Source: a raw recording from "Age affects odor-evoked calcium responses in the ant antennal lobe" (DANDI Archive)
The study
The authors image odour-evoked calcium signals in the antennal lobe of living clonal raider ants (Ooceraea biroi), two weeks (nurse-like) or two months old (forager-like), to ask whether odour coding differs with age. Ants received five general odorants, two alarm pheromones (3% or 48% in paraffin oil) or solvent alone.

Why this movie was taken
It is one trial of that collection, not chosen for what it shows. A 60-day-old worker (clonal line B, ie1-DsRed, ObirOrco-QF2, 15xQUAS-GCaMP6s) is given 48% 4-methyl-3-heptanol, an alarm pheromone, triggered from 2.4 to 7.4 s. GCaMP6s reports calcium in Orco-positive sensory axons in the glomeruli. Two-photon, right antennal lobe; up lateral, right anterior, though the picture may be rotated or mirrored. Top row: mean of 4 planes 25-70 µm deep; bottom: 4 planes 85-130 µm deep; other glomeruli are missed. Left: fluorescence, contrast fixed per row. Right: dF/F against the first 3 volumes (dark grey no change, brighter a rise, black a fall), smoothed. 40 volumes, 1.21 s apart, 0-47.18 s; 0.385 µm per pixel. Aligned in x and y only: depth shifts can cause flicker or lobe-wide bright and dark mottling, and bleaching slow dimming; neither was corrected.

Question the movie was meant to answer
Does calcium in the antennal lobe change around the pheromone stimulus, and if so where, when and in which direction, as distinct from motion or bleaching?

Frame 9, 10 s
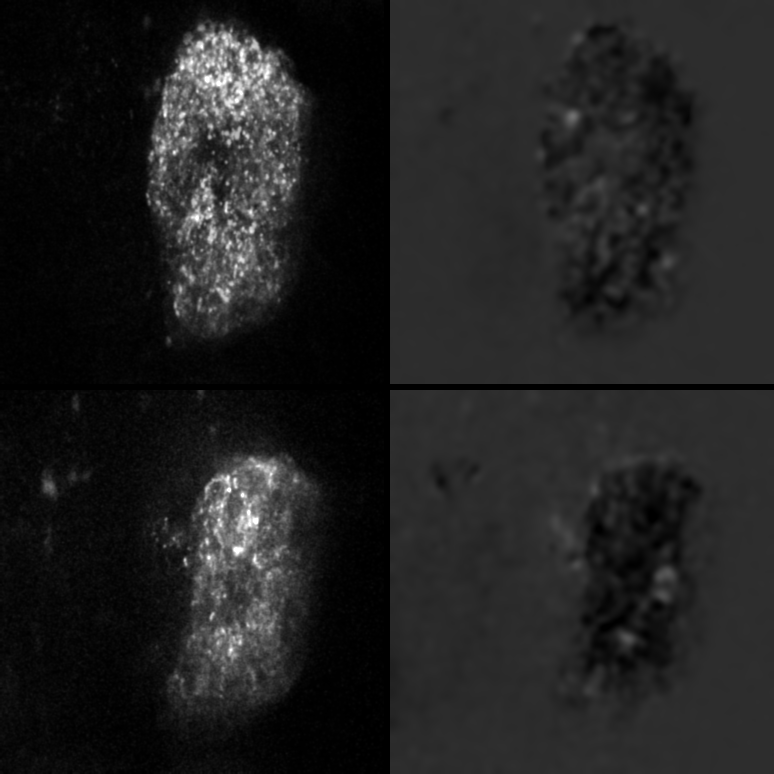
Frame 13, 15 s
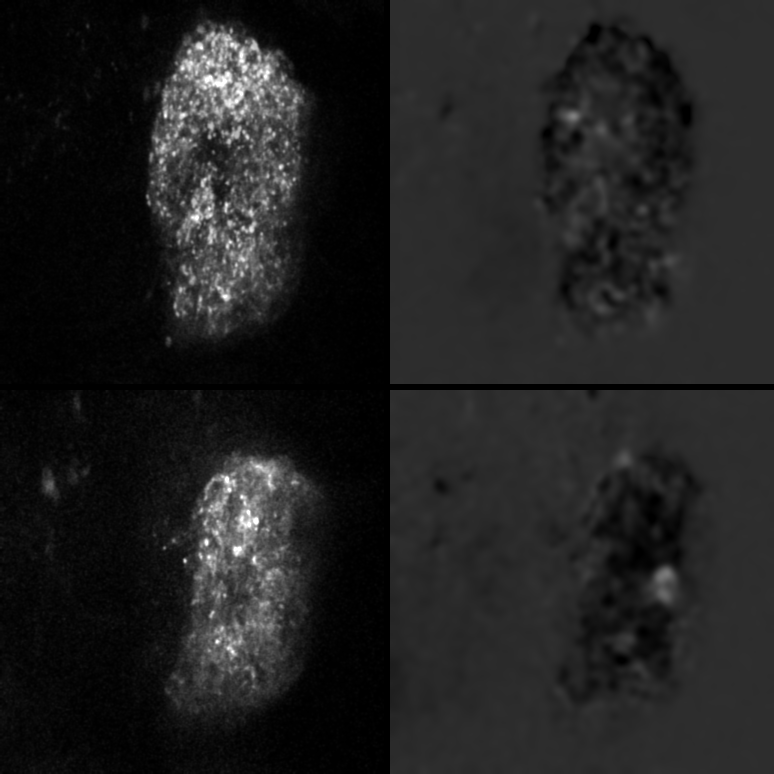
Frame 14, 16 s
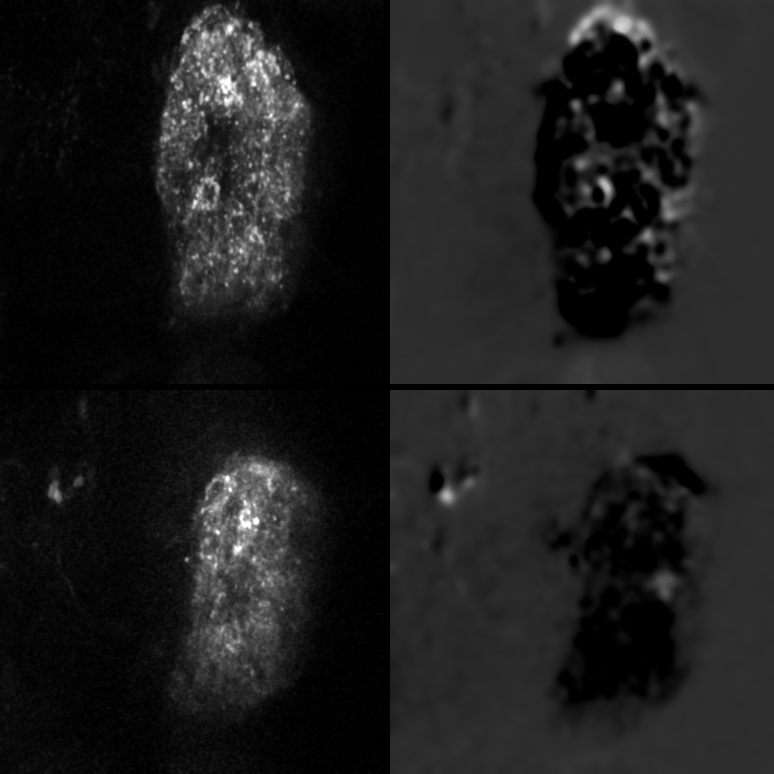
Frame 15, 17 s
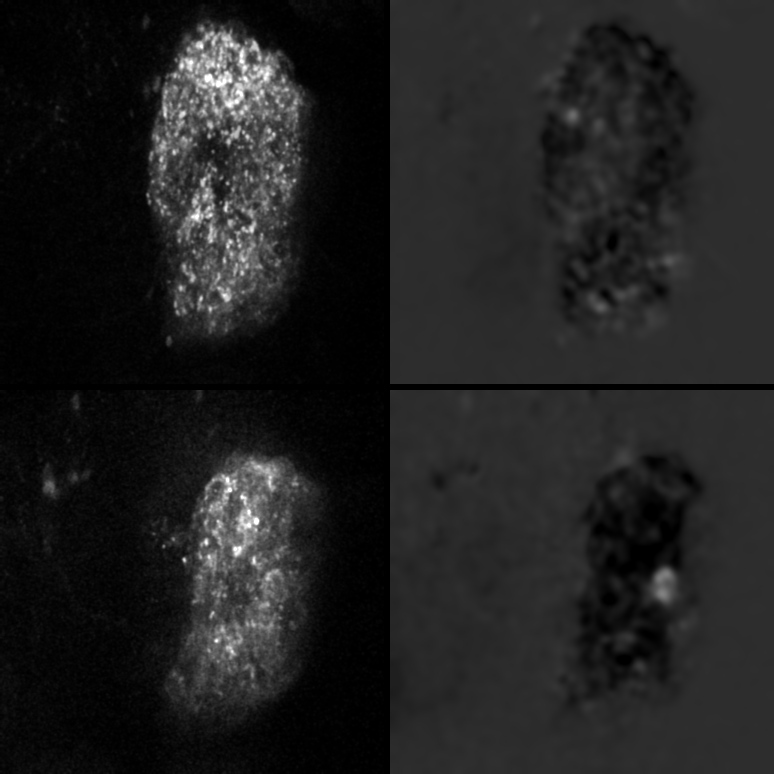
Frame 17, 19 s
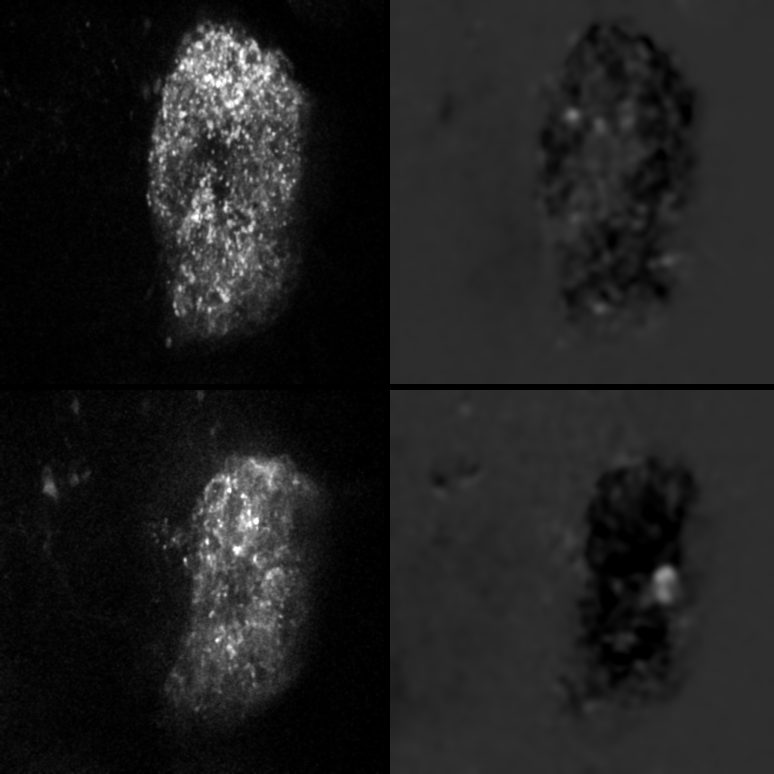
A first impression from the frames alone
One glomerulus shows a calcium rise that starts near the end of the pulse, keeps building for about 12 s and lasts some 30 s. Seen: a compact GCaMP6s patch appears at about 7 s, is strongest near 19 s, holds to about 28 s and nears baseline by 42-47 s. It returns to the same site after the 16, 21 and 39 s displacements. Established: GCaMP6s decay alone is too fast for this course. Inference: lingering pheromone, persistent receptor firing or prolonged presynaptic calcium could sustain it; a slow alarm signal in a single labelled line would outlast the cue. The notes record a similar course in a second pheromone trial and no sustained rise with solvent.

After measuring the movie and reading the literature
Slow, long-lasting alarm-scent response in one ant glomerulus
After a five-second puff of alarm scent, one small spot in this ant's smell centre brightened for about ten more seconds and stayed raised for about half a minute, in both trials examined, but the very slow start appeared in only one of them and a general odour in another ant also gave a slow response.

First, what could not be tested: odour at the antenna, firing of the receptor cells, other odours in this ant, and motion in depth. Without them the cause of the slow response stays open.

What is seen is solid. When this 60-day-old clonal raider ant receives five seconds of alarm alcohol, calcium rises in a compact patch of receptor axons at the front edge of the deep antennal lobe. Raw fluorescence climbs 43% by 19 s while the surroundings dim by about a fifth; among 230 equal patches of the lobe it is the strongest, by about ten robust standard deviations. It is at 4-22% of its maximum at pulse end and reaches 90% at 17-19 s. The displacement at 21-22 s interrupts it but comes after the rise.

The patch and its long tail appear in 2 of 2 alarm-odour trials of this ant (trace correlation 0.87). The very slow start does not: in the repeat, about half of the peak is reached by 6 s and 70% by 8.5 s. The end is uncertain too. In the main trial raw fluorescence nearly returns, yet relative to the dimmed surround 57-69% remains; in the repeat, fitted decay runs from 17 to 71 s depending on the reference.

The solvent trial shows no pulse-locked patch (0 of 1), but is not perfectly quiet: a dim edge region beside the site creeps to +0.47 over the trial. Slow drift can therefore make sizeable late changes here, although not a rise locked to the pulse in two trials. Each deep picture is a mean of four planes 15 um apart, so depth shifts or overlapping glomeruli could distort the time course, and the late tail most of all.

Of two other older ants given the same odour, one has a slow patch and one is confounded. In the single unrelated-odour movie, 3% 3-hexanone in a young ant also gives calcium that rises 3-6 s past the pulse and decays over 16-25 s. It is faster than the main trial, but odour, dose, age and glomerulus all differ.

My reading, inferred, is an ordinary alarm-odour response slowed by odour arrival and clearance plus slow axonal calcium and sensor. Neural persistence is possible, not shown. The authors' own peak window (frames 9-14) and summation to frame 40 treat late peaks as usual, and their Fig. 3 caption says that such time courses are plotted. Prolonged axonal calcium is known in flies (PMC5960692). What is new is the course in two trials of one ant.

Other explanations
(1) Neural persistence (receptor firing or presynaptic calcium outlasting the odour), about 22%. For: main trial slower than 3-hexanone; in Drosophila receptor-axon calcium is sustained beyond what firing and sensor kinetics predict (PMC6581506). Against: nothing here separates it from lingering odour; slow tails are not confined to alarm odour. (2) Depth drift as the whole cause, about 10%. For: in the same-ant solvent trial an edge ROI beside the site creeps to +0.47 and a nearby +0.26/-0.28 pair appears without odour; the plane averages are 15 um apart. Against: odour-trial patches start within or just after the pulse, appear in 2 of 2 trials, exceed all other deep ROIs (about 10 and 6 sd; the solvent's largest fixed-grid rise is +0.26), and raw rises while the surround falls. Drift very likely shapes the late part of the curve. (3) Bleach-correction artefact, about 3%: raw fluorescence rises too, but the relative tail depends on the correction. (4) Carry-over from earlier trials (21 per ant), about 5%, mostly as a change of baseline: patch/surround at rest is 0.79 in main, 1.67 in the repeat, and 2.27 at a bright spot at about the same place in solvent, falling to 1.80. Trial order is known only for main; untested.

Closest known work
Nearest, opened: PMC11265976, same recordings, time courses of six alarm-responsive glomeruli plotted; what differs is only that persistence for alarm odour is not discussed in the parts read. PMC5960692 (opened, passages): Drosophila receptor axons show odour-specific 'prolonged' post-stimulus calcium, with PID-checked pulses; most positive responses return within a 20 s recording. PMC6581506 (opened, passages): sustained receptor-axon calcium during long stimuli; not tens of seconds after a pulse. PMC2841603 (opened, passages): Camponotus fellah projection neurons, slow return over several seconds and some maxima after the pulse; other cell type, 1 s pulses. The same laboratory's paper on 90-day-old ants (ref. 18) was not found in the open collection. Left as new: only the measured course of this patch in two trials of one ant.

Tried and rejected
The fast medial spot of the repeat trial (y130, x185) as proof that odour left early: rejected, its baseline frame 3 is a motion jump and only some 20-35% over frames 1-2 remains. rec_16048816 as a repeat: rejected, its rise coincides with a lobe-wide step. Peak-picking on smoothed pixels: rejected, it also finds risers at dim edges, including +0.59 in solvent; a fixed grid of 10 px ROIs with a lobe-wide null was used instead. Not done: co-registering the solvent trial to the odour trials to place exactly the same ROI; the sites were matched by eye. Searches on very prolonged receptor responses and odour delivery gave no opened paper that settles the cause. My first version wrongly gave 8-10 sd for both trials (it is about 10 and 6) and overlooked the early rise of the repeat and the solvent edge creep.

